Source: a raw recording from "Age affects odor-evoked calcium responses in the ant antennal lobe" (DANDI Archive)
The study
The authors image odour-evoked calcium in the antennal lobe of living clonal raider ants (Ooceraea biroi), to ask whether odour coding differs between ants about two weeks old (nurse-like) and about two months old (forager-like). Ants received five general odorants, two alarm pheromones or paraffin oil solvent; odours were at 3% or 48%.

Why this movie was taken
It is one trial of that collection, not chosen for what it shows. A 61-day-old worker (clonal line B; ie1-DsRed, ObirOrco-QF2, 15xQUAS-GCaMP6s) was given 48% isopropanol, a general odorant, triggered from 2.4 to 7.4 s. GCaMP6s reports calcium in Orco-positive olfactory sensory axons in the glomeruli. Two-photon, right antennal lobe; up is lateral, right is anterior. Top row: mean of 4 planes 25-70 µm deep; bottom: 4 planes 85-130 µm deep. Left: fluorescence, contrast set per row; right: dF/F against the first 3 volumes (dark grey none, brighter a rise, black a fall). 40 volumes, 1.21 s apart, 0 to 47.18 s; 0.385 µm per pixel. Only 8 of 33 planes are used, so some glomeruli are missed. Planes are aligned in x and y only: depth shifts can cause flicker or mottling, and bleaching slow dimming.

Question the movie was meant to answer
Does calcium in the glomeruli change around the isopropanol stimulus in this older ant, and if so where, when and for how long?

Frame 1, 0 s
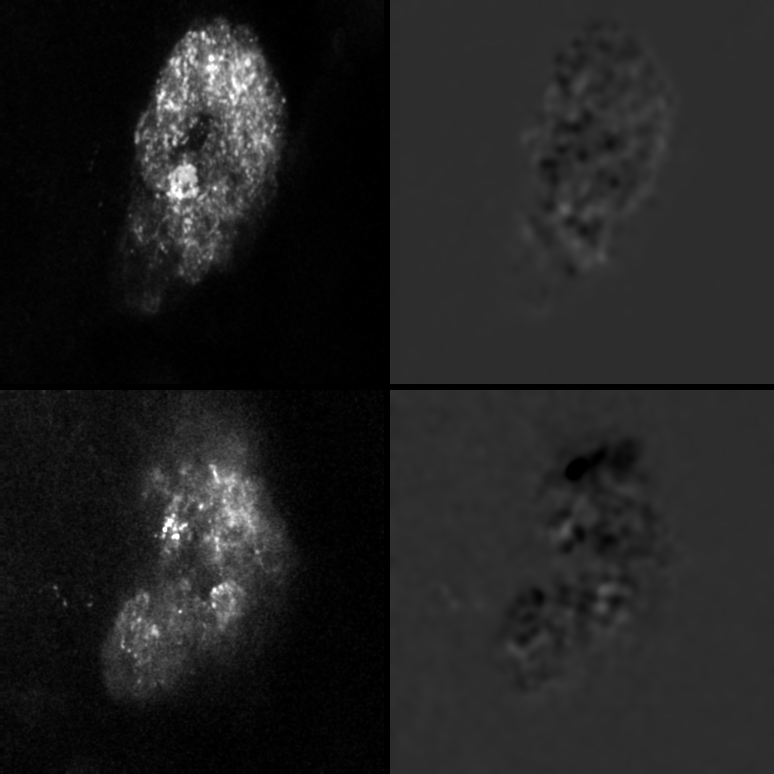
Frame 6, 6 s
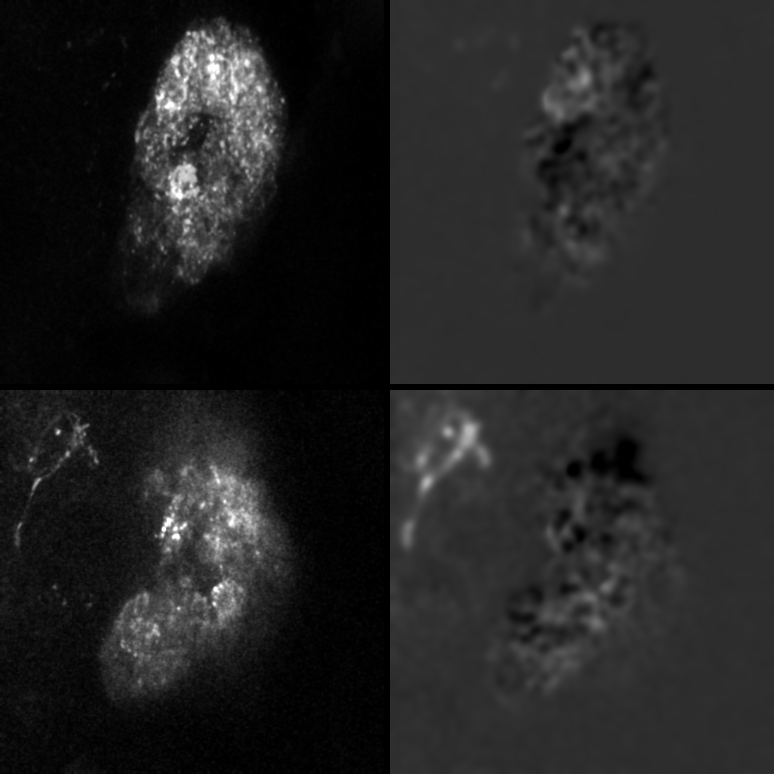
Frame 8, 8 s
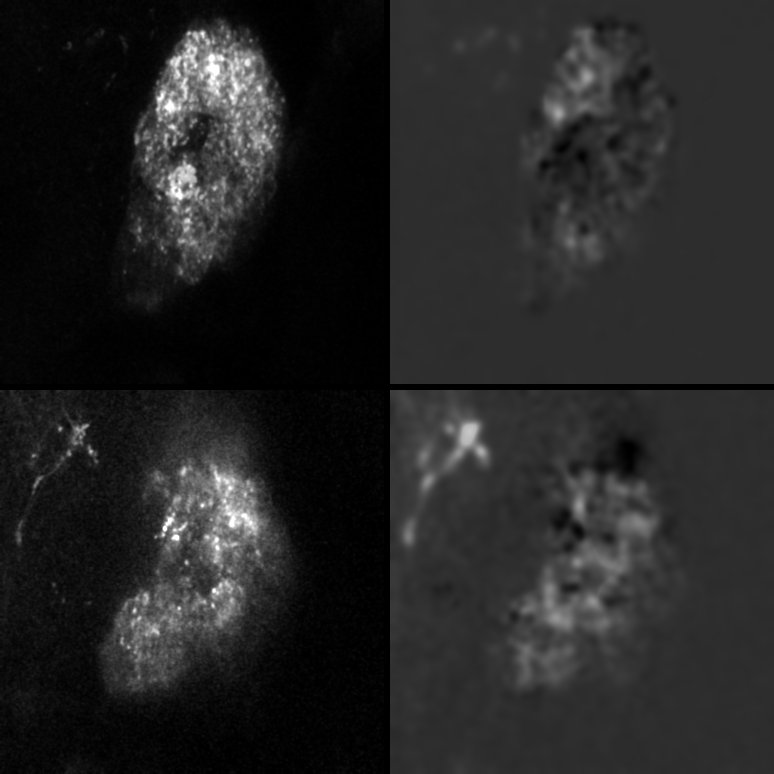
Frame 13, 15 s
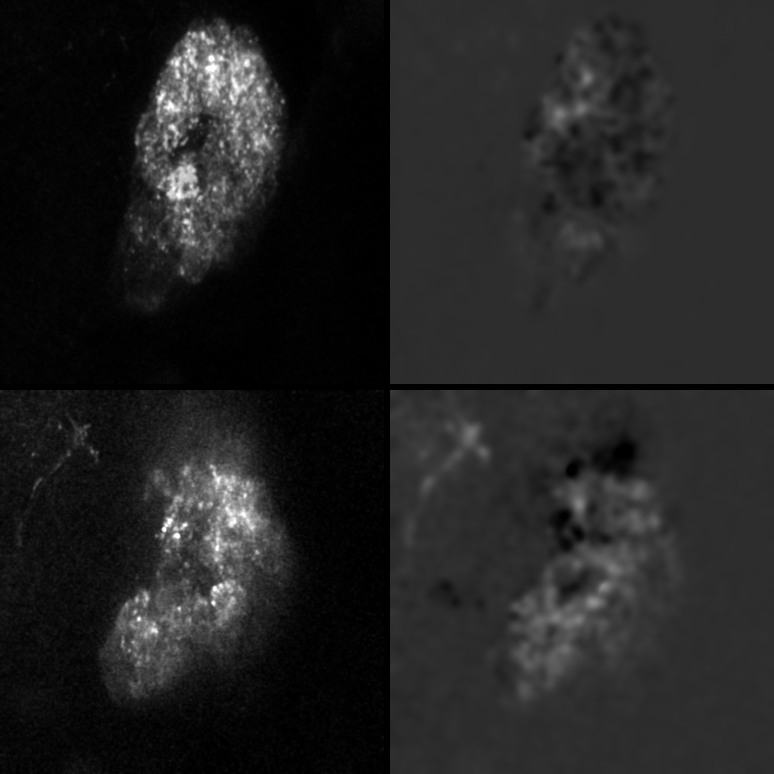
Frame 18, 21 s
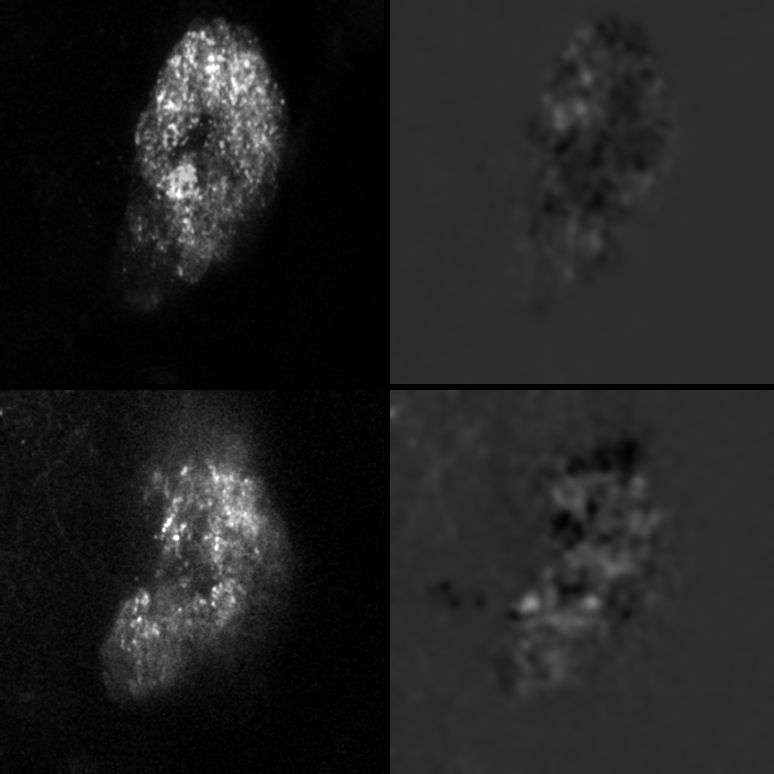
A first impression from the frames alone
A branching, beaded neurite outside the lobe switches on during the odour pulse, before the glomeruli do. Frames: the arbor is invisible at 0-4 s, visible along its whole length at 5 s, brightest at 6-7 s, and fades along all branches together until almost gone by 21 s. Glomerular rises first appear at 6-7 s. Inference: one off-target or unusually placed labelled neuron fires after the trigger. The background describes reporter only in olfactory sensory axons in glomeruli, so this cell is unexplained. Its early onset suggests it does not simply follow the strong glomerular signal; it could be driven by airflow, arousal or a very sensitive olfactory input. My earlier notes record posterior fibres at about 5 s in other recordings, including one at 3% odour.

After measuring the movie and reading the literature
A fibre outside the ant's smell centre lights up
In an ant engineered so that its smell-sensing nerve endings glow when active, a branching fibre outside the smell centre lit up during one odour puff and faded over about 20 seconds; it was seen again, dimmer, in one of two other recordings of that ant, and the cause of its activity was not tested.

The tests that would settle this could not be run: no solvent, clean-air or single-plane data were offered. So what drives the fibre, and what cell it is, stay untested.

What is seen: in this trial a beaded, branching process outside the antennal lobe is dark for four volumes, rises in volume 5, peaks at 7.3 s and decays with a 6.7 s time constant. All five of five segments behave alike. Volumes matched for lobe depth lack it, which makes a focus shift unlikely, although lobe texture does not test local tissue motion and a slow depth component does correlate with brightness (r -0.68). Each panel averages four planes, so the branching may merge fibres at different depths; averaging cannot produce the time course.

Does it come before the glomeruli? Not in general. It leads the deep glomeruli by about a volume, but in the top row outside fibres and glomeruli rise together, and in one other ant the glomeruli lead.

Does it repeat? The same shape returns in one of two other trials of this ant, with ethylpyrazine, dimmer and later; it was not found in the other isopropanol trial. Counting any off-lobe rise, the largest event starts at volume 5 or 6 in at least one row in four of five other movies, including all three other ants. That is a lenient count: two rows per movie, only one movie positive in both, no depth correction, and late top-row counts of similar size in the main movie. Three of six movies also show later rises with no odour event.

Identity: in one of three other ants, given 3% isopropanol, bright soma-like bodies lie above a tuft that brightens at volume 5 above every rest volume, while no lobe area in the sampled planes rises by over 20%. That ant's frames 4 and 5 differ in depth. In another ant, the tuft below similar bodies darkens instead. I infer an off-target central neuron at 0.6, with stray sensory axons as the main rival.

In print: the nearest paper I opened describes off-target reporter in larvae of what appears to be this same line; the mosquito Orco-QF2 case is similar. Neither shows activity in adults. The source paper, in the passages read, treats the line as specific to sensory neurons and analyses only the lobe. The line's founding paper and the source figures were not available, so novelty is not secure.

Overall: the off-lobe activity is real, the claimed early lead is not established, and the finding is mainly a caution about reporter specificity.

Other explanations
(1) Depth or local tissue motion brings a static fibre into the planes. For: other thin fibres and puncta flicker, texture PC0 correlates at -0.68. Against: matched rest frames lack it, smooth decay over 15 s. About 5%; local non-rigid motion not excluded.
(2) Orco-positive sensory axons running outside the lobe (antennal or mouthpart). For: this line labels them, and such axons are known in insects. Against: soma-like bodies beside a similar tuft, in only 1 clear ant. About 25%.
(3) Glia, trachea or autofluorescence. Against: beaded branching form and calcium-like decay. About 4%; remainder unassigned.
(4) Chance spontaneous event. For: smaller off-lobe rises around 27-30 s in 3 of 6 movies with no odour event (not depth-tested); the same ant's other isopropanol trial lacks the arbor. Against: volume-5/6 start in 5 of 6 movies in at least one row. About 20% for the main arbor's timing.
Driver, if stimulus-evoked: odour, valve/pressure/humidity change, or arousal; untested, and I do not rank them.

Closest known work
PMC13692247 (opened), nearest: clonal raider ant larvae, Orco-promoter GCaMP6s line with off-target or leaky expression in a maxillary cell and in the labrum. Same: leaky label in what appears to be the same line. Differs: larvae, peripheral cells, no activity. Left as new: activity in an off-lobe process in an adult.
PMC11917485 (opened): Aedes orco T2A-QF2 brains with spurious central label, attributed to 3xP3 markers. Differs: mosquito, fixed tissue, different marker, no activity.
PMC5063964 (not opened, abstract): Anopheles Orco-positive axons from the labella reach the SEZ; precedent for rival 2.
PMC9142144, PMC9917304 (not opened, abstracts): odour responses in fly lateral horn and bee higher centres, with intended drivers.
Hart et al. 2023, the line's founding paper (PMC10334690), could not be opened, so an adult description there is not excluded. PMC13733831: abstract only.

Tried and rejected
Tests needed: (a) depth match, run, passes for the main arbor; (b) recurrence in the same ant, run, 1 of 2; (c) other ants, run, mixed; (d) onset against glomeruli in the same row, run, fails in the top row; (e) solvent or clean air, cannot be run; (f) tracing in all 33 planes, cannot be run.
Results against the reading: onset lead reversed in rec_16049179's top row (outside 22%, glomeruli 46% of peak at frame 5). Deep-row maximum is at volume 22 in rec_16049179, 9 in rec_16037596 and 7 in rec_16046176; the top-row maximum is late in rec_16046176 (395 px at volume 25 against 126) and slightly late in rec_16046242 (105 against 92); the main top row has 467 px at volume 26 against 479, so the top-row count is not specific. The event score does not correct for depth, and ROIs chosen for rising must rise, so only their onset time is informative. Darkening tuft in rec_16037596. Glomerular baselines in rec_16046176 and rec_16034692 are unsettled.
Processing: each row is a mean of four planes 15 um apart, so branches at different depths, possibly from different cells, can be merged into one 'arbor'; the loop seen in frames 5-6 differs from frames 7 on. Averaging cannot create the rise and smooth decay. The left panel is fluorescence, so dF/F scaling is not the cause; x-y alignment follows the lobe and does not fix depth. Volumes are scanned plane by plane, adding up to 1.21 s of timing uncertainty between depths.

